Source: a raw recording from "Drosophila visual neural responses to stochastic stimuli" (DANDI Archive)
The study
The authors image neurons of the motion-detection circuit in the optic lobe of living fruit flies during visual stimulation. They alter ion channel expression in single cell types to ask how the timing of excitatory and inhibitory inputs bears on the speed tuning of motion detection.

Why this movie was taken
It is one recording of many, from control and manipulated flies, collected to measure visual responses of individual cell types. This female fly overexpresses the potassium channel slowpoke in Mi1, medulla neurons that excite the light-edge motion detector T4. Mi1 carries GCaMP6f (brighter when calcium rises), imaged by two-photon microscopy at 930 nm. One greyscale fluorescence panel; scale not recorded; the picture may be rotated or mirrored. The clip is a mid-session excerpt, 0 to 59.69 s, 195 frames about 0.31 s apart, each averaging 4 raw frames, so faster changes are blurred. Times assume 13 Hz; a header entry of 3 Hz is taken to be an error. Stimuli were used in the session, but what was shown during this clip is not stored. Frames appear already motion-corrected (black margins or jumps possible), with 1 px smoothing and fixed contrast; bleaching is not corrected. Horizontal stripes or uniform background flicker are probably stray stimulus light. The clip was not chosen for its content and may be uneventful.

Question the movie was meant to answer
Does Mi1 calcium fluorescence change over this minute, and if so where, when, and similarly or differently across the field?

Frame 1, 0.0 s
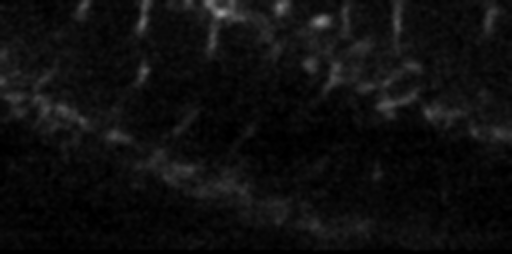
Mi1 neurons repeat about once per visual column, so neighbouring cells sample neighbouring points in space. From other work, each Mi1 has a cell body in the medulla cortex and one neurite running through the medulla, with arbors mainly in layers M1, M5 and M9/10. Light makes photoreceptors hyperpolarise L1, which then releases less inhibitory glutamate, so Mi1 depolarises, admits calcium and excites T4 dendrites in M10 with acetylcholine. L1 is not the whole story: Mi1 still responds to light when its own glutamate-gated chloride channel is removed, and GABA-dependent circuits contribute (PMC6845231). Slowpoke is a BK potassium channel opened by depolarisation and calcium, so extra copies should probably repolarise Mi1 sooner and shorten its output. This recording tests what calcium signals remain, and whether columns share them.

Here the Mi1 population is seen in an optical slice. Its arbors probably form the continuous diffuse band crossing the field obliquely, and a second, patchier row of branched pieces and swellings; which layers these are cannot be fixed without orientation. The thin, separated streaks are probably columnar neurites, cut short where they leave the focal plane. GCaMP6f is dim overall, with a few brighter spots among the neurites and swellings. That fits low resting calcium, but brightness also depends on indicator level and how much membrane lies in focus, so one frame cannot identify active cells.

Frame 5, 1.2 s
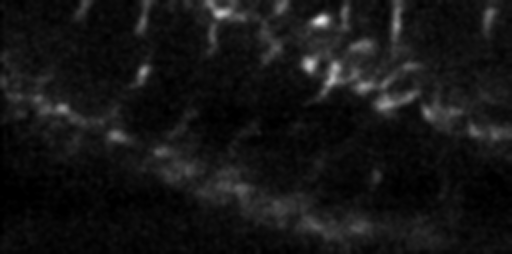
Calcium is rising across much of the Mi1 population, so extra slowpoke has not silenced these cells. In the patchy arbor row, one swelling brightens first, already visibly by 0.3 s, and keeps climbing to about three times its starting level at 1.2 s. The forked branch beside it follows, mainly after 0.6 s, and the looped branches further along are brightest at 1.2 s. The branched piece near the columnar neurites instead peaks around 0.6–0.9 s and is already dimming. In the diffuse band, spots at one end lead, while the far end gains later but proportionally more, roughly doubling. Several columnar neurites brighten too.

The dark background also lifts slightly between 0.3 and 1.2 s. That is far too little added light to explain the arbors, but it may be stimulus light leaking into the recording, which would mean that the flies' screen was brightening as Mi1 calcium rose. The likeliest cause is therefore depolarisation opening voltage-gated calcium channels as L1 inhibition lifts. The stagger would fit columns seeing brightening at different moments, but the stimulus itself is not recorded. GCaMP6f decays over hundreds of milliseconds, so brief depolarisations could sum into this slow climb.

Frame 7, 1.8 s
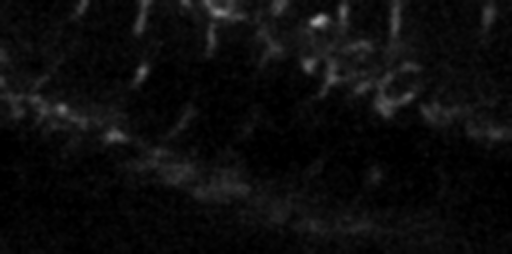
Calcium is now falling across most of the Mi1 population, so the rise was a transient lasting about a second. The far end of the diffuse band and the outlying pieces of the patchy arbor row lose much of their signal by 1.5 s. The forked branch, the swelling beside it and the loop base decline over both steps, the swelling from its peak to less than half. The branched piece and several columnar neurites fade less.

This pace is close to GCaMP6f's own decay, so calcium entry probably fell sharply soon after 1.2 s, leaving pumps and exchangers to clear the rest. The dark background drops in the same step, at 1.5 s, as it would if the screen dimmed; renewed L1 inhibition would then close the calcium channels. Extra slowpoke could hasten repolarisation, but separating it needs the stimulus and control flies.

The arbors keep much the same outlines while they dim, so a change of focus is not needed to explain the fade. The largely shared fall makes column-by-column timing less certain than I suggested earlier.

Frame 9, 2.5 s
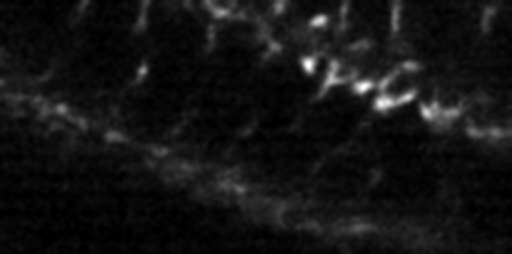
Mi1 calcium surges again, more abruptly than in the first transient. At 2.2 s the swellings and loop base in the patchy arbor row gain only a little while the diffuse band is still dim. By 2.5 s that stretch, from the swelling beside the forked branch to the row's outer end, brightens strongly in a single step, most arbors about doubling or more. Several neighbouring arbor pieces rise together, which favours shared input, probably release from L1 inhibition by brightening, over column-by-column timing. A thin neurite running from the loop's base toward the diffuse band also becomes visible, probably part of the same cell.

The response is uneven. The branched piece and the columnar neurites near it change little, while columnar neurites beside the patchy row brighten, and the diffuse band nearly doubles from a low level in its middle and far end. Calcium entry may be concentrated in particular arbors, or these may be different cells with different input.

Fine background striping starts at 2.2 s, just as the row begins to rise. If it is stimulus light, the display probably changed then, which would make this a visual response; the striping itself is much too weak to be the arbor signal. Extra slowpoke evidently does not prevent a second strong calcium rise soon after the first.

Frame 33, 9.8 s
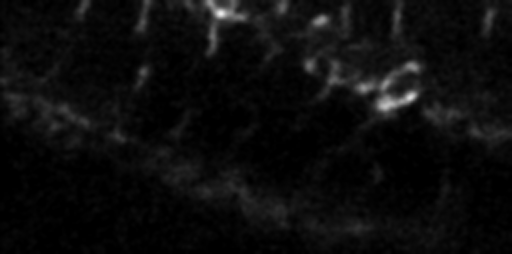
Mi1 calcium activity now separates by location, with neighbouring arbors following different time courses. In the patchy row, the forked branch and loop are brightest around 3–4 s. The fork, the swelling beside it and the row's outer end then dim over the next few seconds, while the loop and the small swelling beside it stay bright until about 9.5 s, interrupted only by one dip at 8.6 s, and fall at 9.8 s. The neurite below the loop stays visible throughout, supporting one cell. The branched piece near the columnar neurites does the reverse, brightening from about 8 s to a peak at 9.5 s. The diffuse band weakens after 3 s and recovers between about 7 and 9.5 s.

These opposite changes within one image argue against focus or stray light as the main cause, and they weaken my shared-input reading at 2.5 s: columns probably receive partly different visual input. The fine striping ends at about 7.1 s and the background then flickers more broadly, so the display probably changed state. From then on most arbors fluctuate together, for example rising at 8.9 s and dimming at 9.8 s as the background does. The loop's signal outlasts GCaMP6f decay by seconds, so calcium must keep entering, or re-enter in bursts. Extra slowpoke therefore does not limit Mi1 to brief calcium signals, though it may still shorten individual depolarisations.

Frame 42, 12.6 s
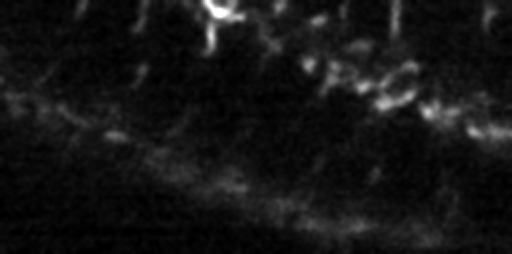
Mi1 calcium now shows a shared fluctuation overlaid on local responses. Most of the population is dim at 10.2–10.5 s, then by 10.8 s the branched piece near the columnar neurites brightens strongly, the middle of the diffuse band rises and the loop partly recovers. The dark background dips and recovers at the same times. If that is stimulus light, a screen dimming and brightening for all columns would explain the shared part, through L1.

Local timing then matters more. The outermost arbor in the patchy row brightens at 11.7 s, slips back, and rises further to 12.6 s. The arbor between it and the loop stays weak until 12.6 s, then doubles in one step as the swelling, fork and loop also gain. The outermost arbor leading its neighbour is not a smooth wave along the row; patchy, column-specific input is likelier. The jump at 12.6 s comes just after fine striping returns to the background at 12.3 s, about 10 s after it first appeared with the surge at 2.5 s, so the same change of the display probably drives both. The loop answers much less strongly this time. The band's far end also brightens at 12.6 s, perhaps because the same columns are active in both layers, but the cells cannot be traced between them.

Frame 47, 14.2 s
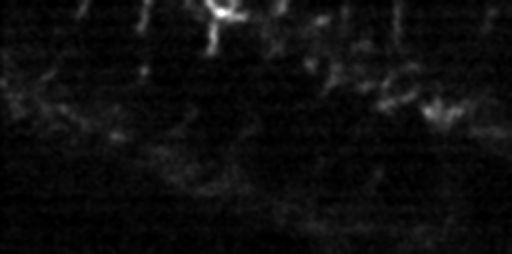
Calcium is now draining from much of the Mi1 population, but arbors peak and fall at different times. In the patchy row, the outermost arbor, which rose first, also falls first, dropping by 12.9 s. Its neighbour peaks at that moment and remains the brightest of this stretch at 14.2 s. The fork stays strong through about 13.2 s, while the loop fades gradually and both are weak by the end. This supports separate, column-specific inputs, with L1 inhibition probably returning at different moments.

The middle-to-far diffuse band fades alongside the outer row, again fitting activity shared between layers of the same columns. The branched piece near the columnar neurites stays bright, arguing against a field-wide loss of signal, although its near-saturated core could hide modest change.

The neighbour's decline over more than a second outlasts simple GCaMP6f decay, so some calcium entry or slow clearance probably continues. BK channel overexpression therefore does not impose a uniform, rapid shutoff.

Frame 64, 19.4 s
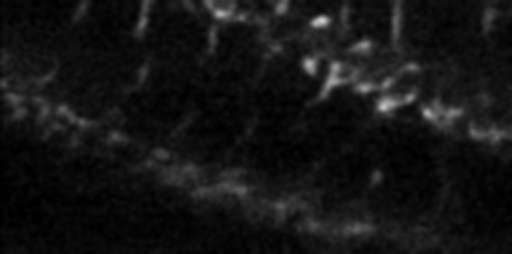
Mi1 calcium first sinks into a quiet spell, then returns in a broad surge. In the patchy row, the fork stays weak and the outermost arbor's neighbour falls to a low level by 17.5 s. The branched piece near the columnar neurites, bright since 10.8 s, also loses about half its signal between 15 and 17.5 s, so its long response was not permanent. The fine striping lasts until about 17.2 s, so these responses run down while the display is probably still in the state that started them, which suggests adaptation or a locally changing pattern.

Between 18.5 and 19.4 s, the row from the swelling to the outermost arbor brightens together, roughly doubling or more, and the band's middle and far end rise too. The branched piece and the columnar neurites near it gain only slightly at 19.1 s and slip back. Much the same group surged at 2.5 s, but this time without striping: the whole background brightens at 19.1 s, far less than the arbors do. A brightening of the screen shared by many columns, lifting L1 inhibition, is therefore the likeliest cause, with the row responding more strongly than its surroundings. Even with extra slowpoke, Mi1 can still mount a large calcium rise after seconds of low activity.

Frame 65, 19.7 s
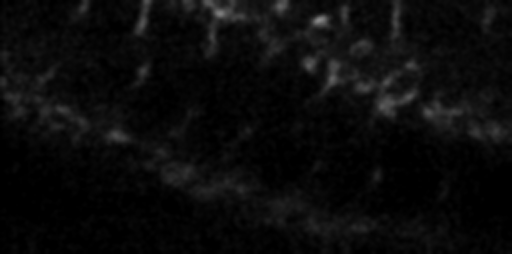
Mi1 signal falls across the whole field, most steeply along the patchy row, from the swelling through the fork and loop to the outermost arbor, which all roughly halve. The diffuse band loses about as much along its length, and the branched piece and columnar neurites dim as well, though less. So the drop is wider than the group that surged at 19.4 s. The dark background falls at the same step, as it would if the screen darkened and L1 inhibition returned in all columns at once, ending calcium entry.

A few fine outlines change: a solid piece above the row becomes a faint ring, and one spot in the diffuse band stands out while its neighbours fade. Most arbors nevertheless keep their shape as they dim, so a small depth shift may contribute but probably does not cause the fall. The drop within 0.3 s is near the limit of GCaMP6f decay, so it cannot be credited to faster repolarisation by slowpoke.

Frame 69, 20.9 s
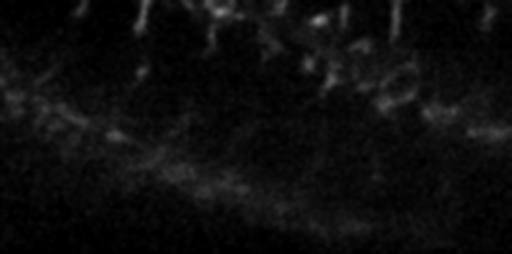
Mi1 calcium stays low overall, with one small rise and fall that is probably only partly neural. The patchy row dims a little more by 20.0 s, recovers at 20.3 s, peaks at 20.6 s and drops by 20.9 s, leaving the fork, swelling and loop slightly below where they began. The middle of the diffuse band follows the same course.

Unlike the surges at 2.5 and 19.4 s, this rise includes the columnar neurites and the branched piece near them. A brief brightening shared by all columns could depolarise the whole population. The dark neuropil gains little, which argues against added stray light. However, the arbors also look crisper at 20.6 s, and the spot on the thin neurite between layers fades while the ring above the row becomes a wedge, so brain movement probably contributes. A shared fall within 0.3 s is thus weak evidence for fast repolarisation by slowpoke.

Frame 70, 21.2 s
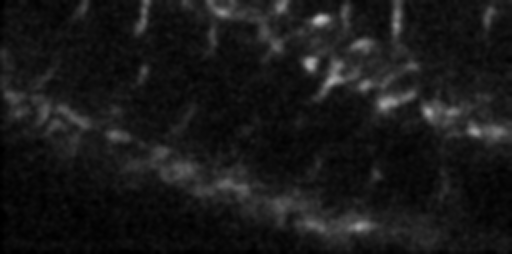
Mi1 calcium surges again, most strongly in the group that rose at 2.5 and 19.4 s. Within 0.3 s, the swelling, fork, loop base and outer arbors of the patchy row about double, and the far end of the diffuse band more than triples, with one spot standing out. The rest of the population takes part more weakly: the branched piece, the band's other end and its middle, and the columnar neurites beside the row all brighten. This is therefore a population-wide rise weighted toward the patchy row and the band's far end.

The dark background brightens sharply in the same step, though by far less than the arbors. If this is stimulus light, the screen became brighter for all columns, and release from L1 inhibition would follow everywhere, with differences set by each column's input or sensitivity. The return under 2 s after the last surge suggests that extra slowpoke leaves Mi1 able to respond repeatedly.

The fork shows a longer arm and the diffuse band finer branches than before, so a small depth shift may add to the gain; brighter GCaMP6f would also make thin branches easier to see. The exact size of the rise is therefore uncertain.

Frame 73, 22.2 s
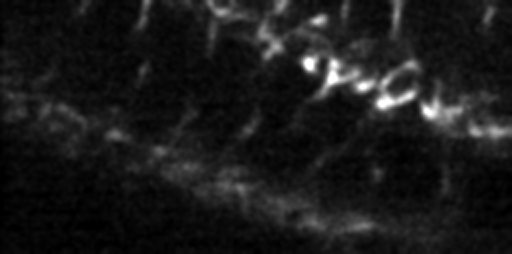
Mi1 calcium climbs in two steps along the patchy row to one of its strongest levels so far. The swelling, fork and loop gain at 21.5 s and slip back at 21.8 s. By 22.2 s the whole stretch out to the outermost arbor brightens sharply, the loop and its neighbours by well over half. Joint release from L1 inhibition remains the likeliest drive, with calcium from a second depolarisation adding to what had not yet cleared. Fine striping returns to the background at 22.2 s, about 10 s after its last start, so the final jump probably answers the same change of display as at 2.5 and 12.6 s. Extra slowpoke evidently still permits closely spaced calcium rises.

The thin neurite from the loop's base is again visible at 22.2 s, and other fine neurites between the layers become clearer. The main outlines hardly change, so calcium explains this better than brain movement.

The branched piece joins in only slightly. The diffuse band keeps the high level it reached at 21.2 s but adds nothing at the final jump, and its bright far-end spot is only a little dimmer. The band therefore follows the first part of the surge but not the last, as if its arbors, or the cells sampled there, respond less to the new stimulus state.

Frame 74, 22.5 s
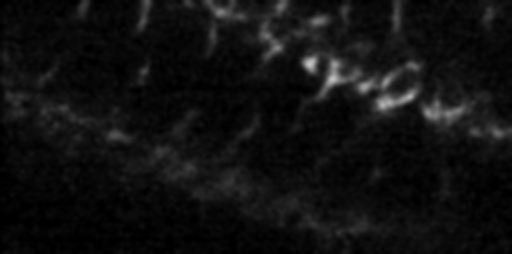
Mi1 calcium falls again just after its peak, probably because calcium entry drops and the remaining calcium is cleared. Within 0.3 s the patchy row loses about 40–55% along its length, from the swelling, fork and loop to the outermost arbor. The diffuse band falls by about as much, and columnar neurites beside the row nearly halve, while the branched piece and the neurites near it fade less. The loss is thus shared across the field but uneven in size.

The dark background, high since 21.2 s, drops in the same step while the fine striping continues. The screen had probably stopped its broad brightening, so L1 inhibition would return in many columns together. Arbor outlines stay almost the same during the fall, so a depth shift is at most a small contributor, even though some thin neurites become hard to see.

Clipped cores at 22.2 s hide the true size of the drop, which is already near the limit of GCaMP6f decay. The speed therefore cannot reveal how much slowpoke hastened repolarisation.

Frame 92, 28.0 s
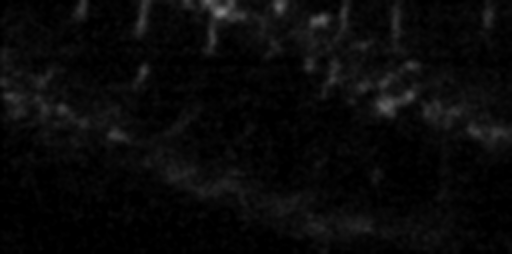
Mi1 calcium narrows from a shared response to a sustained local one, then clears. The fork and swelling recover to about 23.4–23.7 s and fade afterwards, while the outermost arbor and its neighbour are already declining. The loop and the small swelling beside it keep climbing to 25.2 s, then lose more than half their signal by 26.2 s and are weak by 28.0 s. The loop keeps its outline, so calcium explains this better than focus. The neurite running from its base toward the diffuse band is visible through the rise and fades with it, as it did during the first long loop response, so both probably belong to one Mi1 cell.

Columnar neurites stay fairly steady and the diffuse band stays low, so the drive was local: L1 inhibition was probably lifted longest from the loop's column. The fall at 22.5 s therefore did not end the response there. Fine striping continues to about 27.2 s, a second after the loop has largely faded, so the response ends before this state of the display does, through adaptation or a change in the pattern seen by that column. Extra slowpoke still permits seconds of net calcium accumulation, while the final decline could largely reflect clearance and indicator decay.

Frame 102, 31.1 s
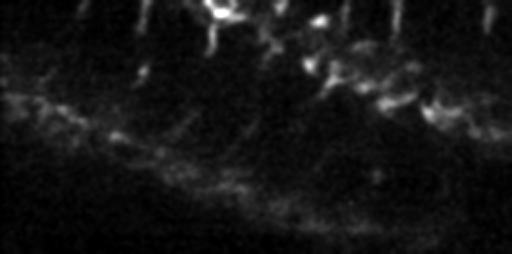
Mi1 calcium recovers from its quiet state in two phases, and the second recruits more of the population than most earlier surges. A small rise by 28.6 s in the fork, swelling, outermost arbor and diffuse band largely fades by 29.5–29.8 s. The branched piece near the columnar neurites gains from 28.3 s and brightens sharply at 30.5 s, together with the swelling, fork and part of the band. By 31.1 s the fork, small swelling, loop base and outermost arbor's neighbour brighten further, and the outermost arbor regains its 28.6 s level.

There is no fine striping in this stretch. The background instead brightens broadly at 28.6 s, darkens at 29.5 s and brightens again at 30.8–31.1 s, roughly in step with the arbors but with much smaller changes. That fits a screen whose overall light level varies, lifting L1 inhibition from many columns at once, with differing column strength. The branched piece can therefore rise with the patchy row, so its earlier absences probably reflect different input rather than fixed separation. Some columnar neurites also brighten and the loop's upper limb lags its base. Extra slowpoke still permits calcium to build over about a second.

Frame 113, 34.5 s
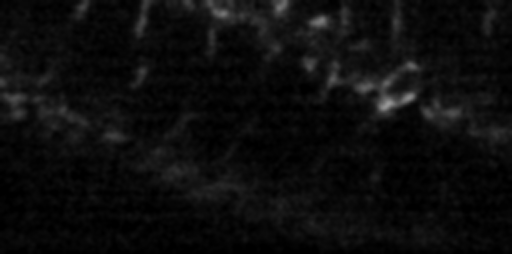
Mi1 calcium switches again from a shared response to one centred on the loop. The surge ends by 31.4–31.7 s, with the swelling, fork, loop base and outermost arbor's neighbour all dimming. After a low spell to 32.3 s, the loop and the small swelling beside it brighten sharply at 32.6 s, peak around 32.9–33.2 s and lose about half their signal by 34.5 s. The arbors on either side, the outermost arbor's neighbour and the larger swelling by the fork, rise and fall with it more weakly. The branched piece near the columnar neurites instead fades through this rise, and the diffuse band weakens overall, so the drive is again local, probably L1 inhibition lifting mainly from the loop's column and those beside it.

Fine striping returns at 32.3 s, again about 10 s after its last start and just before the loop responds, so a recurring change of the display is the probable trigger. The fading branched piece shows that not all columns answer it alike.

The neurite running from the loop's base reappears at the peak and fades with it, as in the loop's earlier strong responses. This supports my guess that both belong to one Mi1 cell, although the band shows no matching strong rise where the neurite heads. The loop keeps its outline, favouring calcium over focus. The fall starts within half a second and takes about a second, which clearance and indicator decay could explain without slowpoke.

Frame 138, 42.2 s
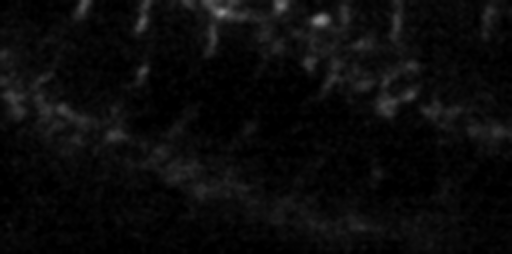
Mi1 activity passes from the fading local response through several brief shared rises. The loop loses most of its remaining signal by 35.7 s. At 36.3 s the whole patchy row brightens for one sample. At 37.5–37.8 s a larger rise takes in the swelling, fork, loop, outermost arbor's neighbour, diffuse band and the columnar neurites beside the row. By 38.2 s most of these have dropped while the fork and the swelling beside it remain clearly raised, so only the end of this rise is local. A faint process continues from the fork's stem toward the diffuse band, probably a neurite of the same cell.

Around 39.4–39.7 s the fork and swelling are weaker, but the diffuse band, the branched piece near the columnar neurites and several of those neurites are brighter. Another rise shared across the field at 41.8 s is gone by 42.2 s, when most arbors are dim.

Fine striping ends at about 37.2 s, and the background then flickers broadly, brightening at 37.5 s just before the main peak and falling again by 38.2 s. Changes in the overall light level of the screen probably drive the shared rises by lifting L1 inhibition from many columns, while the arbors change far more than the background. The rapid falls are near the limit set by GCaMP6f decay and cannot show whether slowpoke speeds them.

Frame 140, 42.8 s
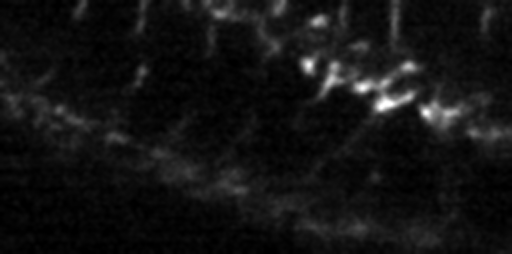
Mi1 calcium surges out of its low at 42.2 s, rising in two steps over about 0.6 s along the whole patchy row. The swelling, fork, small swelling, loop and outermost arbor's neighbour all brighten by 42.5 s and again by 42.8 s, reaching about four times their low level, while the outermost arbor gains less. Such near-synchrony favours joint release from L1 inhibition across these columns, probably by a shared change on the screen. Continued calcium entry or summing of several depolarisations would explain the second step, so extra slowpoke does not cut the rise short within this time.

The branched piece near the columnar neurites does not join, and the diffuse band gains only modestly, mostly in its middle and far end. Fine striping begins at 42.5 s, again about 10 s after its last start. It is far too weak to account for this gain, but its timing suggests that the row is answering the same recurring change of the display. The loop largely keeps its outline, favouring calcium over focus. The neurite from the loop's base becomes clear by 42.8 s, as in each earlier strong loop response, strengthening the case that both are one cell.

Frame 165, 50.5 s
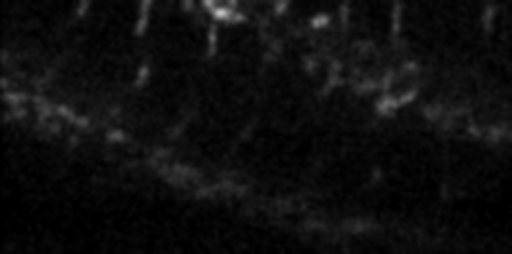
Mi1 calcium narrows from the shared surge to a sustained signal around the loop, comparable in length to its first response at 2.5–9.5 s. The loop and small swelling are bright from 42.8 to 49.2 s, strongest between about 44.6 and 47 s, then decline steadily from 48 s and are low by 50.5 s. The fork and the swelling beside it dip at 44.0 s, recover at 44.6–45.5 s, then fade with the outermost arbor's neighbour, all weak by 47.7 s. L1 inhibition was probably lifted longest from the loop's column, though repeated brief depolarisations could also maintain this signal. Slowpoke channels should open as calcium rises, yet extra copies do not end it for over 6 s.

The fine striping stops at about 47 s. The fork and swelling fall at the same time, while the loop outlasts it by two to three seconds. So the display probably sets when the row responds, but the loop's calcium is sustained or cleared on its own, slower course.

The neurite from the loop's base fades over the same decline, further supporting one cell. The branched piece near the columnar neurites strengthens from 48.0 s and the diffuse band recovers, so the loop's decline is not a field-wide loss. It is slower than GCaMP6f decay alone, so some calcium entry probably continues through it.

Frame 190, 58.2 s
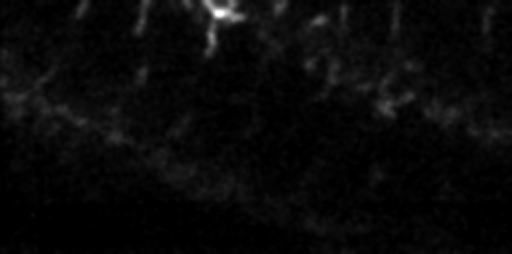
Mi1 calcium rises briefly across the population, falls quiet, and then rises locally in the branched piece near the columnar neurites. At 50.8–51.1 s the whole patchy row, including the loop, brightens again with the middle and far end of the diffuse band and the neurites beside the row, roughly doubling before fading by 51.7 s. The dark background brightens slightly at 50.8 s, as it would if a brighter screen lifted L1 inhibition from many columns together.

Fine striping then runs from 52.3 to about 57.2 s, the sixth such period, but this time the row hardly responds. The outermost arbor's neighbour gains modestly at 52.6–53.2 s, with the swelling, and fades. The loop remains weak, and its neurite does not clearly return. The same change of the display therefore does not always produce the same calcium response, because its pattern differed or because Mi1 or its inputs had adapted.

The branched piece stays low until the striping ends, then brightens strongly to 57.8 s, together with the neurite directly beneath it, and is slightly weaker by 58.2 s. They are therefore probably one cell. The row and diffuse band do not follow, and dim at 58.2 s as the background darkens, arguing against a field-wide artefact; L1 inhibition probably lifted mainly in this cell's column.

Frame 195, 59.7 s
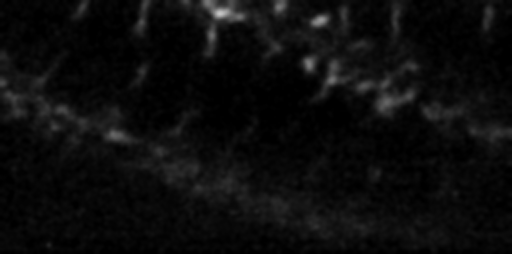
Mi1 calcium is recovering modestly along the patchy row as the clip ends, while the branched piece near the columnar neurites dims from its peak. The activity is again shifting between columns, probably as L1 inhibition lifts from the row's cells and partly returns to the branched cell. The swelling and fork gain most, about doubling from their low at 58.2 s, and they keep much of that gain at 59.7 s as the dark neuropil returns to low signal, so stray light cannot explain it. The loop gains less.

The path is uneven: the swelling, fork and diffuse band rise by 58.8 s, slip at 59.1 s and reach their highest level at 59.4 s. Small shared steps like these recur whenever the background shows broad flicker without fine striping, as here, and probably follow changes in the screen's overall light. The diffuse band, having gained overall, slips at the end.

Over this minute, Mi1 calcium clearly changed, sometimes across many columns and sometimes locally for seconds, on a stimulus cycle of about 10 s that the stray light reveals. Slowpoke-overexpressing Mi1 cells therefore still produce repeated, and sometimes sustained, calcium rises, but whether these are smaller or shorter than normal needs matched control flies and the stimulus record.

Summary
Mi1 neurons relay brightening to T4. From other work, light quiets L1, reducing glutamatergic inhibition so that Mi1 depolarises, calcium enters and acetylcholine is released, with GABA-dependent circuits also contributing (PMC6845231); BK channels such as slowpoke then favour repolarisation. Here, Mi1 cells overexpressing slowpoke still produced repeated calcium rises. Stray light gives a clue to what drove them: fine background striping switched on for about 5 s every 10 s (from about 2.2, 12.3, 22.2, 32.3, 42.5 and 52.3 s), with broad flicker between. The patchy row rose as striping began in the first five cycles, strongly around 2.5, 22.2 and 42.8 s, less at 12.6 and 32.6 s, and hardly in the sixth. After these onsets activity often narrowed to the loop, bright at 2.5–9.5, 22–26, 32.6–34 and 42.8–49.2 s. Between striped periods, brief rises shared by many arbors came at 1.2, 8.9, 19.4, 21.2, 31.1, 37.8 and 51.1 s, roughly as the background brightened. The branched piece near the columnar neurites followed other timing, bright from 10.8 to about 15 s, near 31 s and at 57.8 s. Lifted L1 inhibition is the probable drive, but the images shown are unknown.

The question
Yes: Mi1 calcium fluorescence changed during this minute, and the movie shows where and when clearly. Changes were strongest in the patchy row and the branched piece, and weaker in the diffuse band and most columnar neurites. Responses were partly shared and partly local. Between striped periods, arbors fluctuated together with the background, at the same moment or one frame (0.31 s) later but not earlier, and by several times more than the background itself, as expected if calcium follows changes in screen light. During striped periods, neighbouring arbors separated and responses could last seconds. Opposite changes within one field, and a loop that kept its outline, argue against focus or stray light as the main cause; small depth shifts may affect some frames, especially near 20.6 s, and clipped pixels hide some peaks. Slowpoke's effect cannot be judged here. Of two control recordings examined, one also had arbors staying above twice their baseline for 4–10 s and the other barely changed, so long responses are not peculiar to this fly.

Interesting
1. The loop stayed bright for about 7 s twice (2.5–9.5 and 42.8–49.2 s), longer than GCaMP6f decay and beyond the end of the striping. Calcium entry may have been sustained or repeated despite extra slowpoke. I am fairly confident of the duration, not the mechanism. Voltage imaging alongside calcium, with known light steps and control flies, would test it.

2. A thin neurite below the loop was visible in all four strong loop responses and faded with them, yet the diffuse band showed no matching strong rise at 33 s. Both may be one Mi1 cell with calcium differing between its arbors. Shared identity is likely; the arbor difference is tentative. Sparse labelling with volumetric imaging of whole cells would test both.

3. What looks like the same display change evoked loop responses lasting about 7, 4 and 2 s, and almost none at 52.3 s. The pattern shown may have differed each time, or the column's gain may have adapted. The variability is certain, its cause unknown. Receptive-field mapping, repeated identical stimuli and a dark period would separate these.

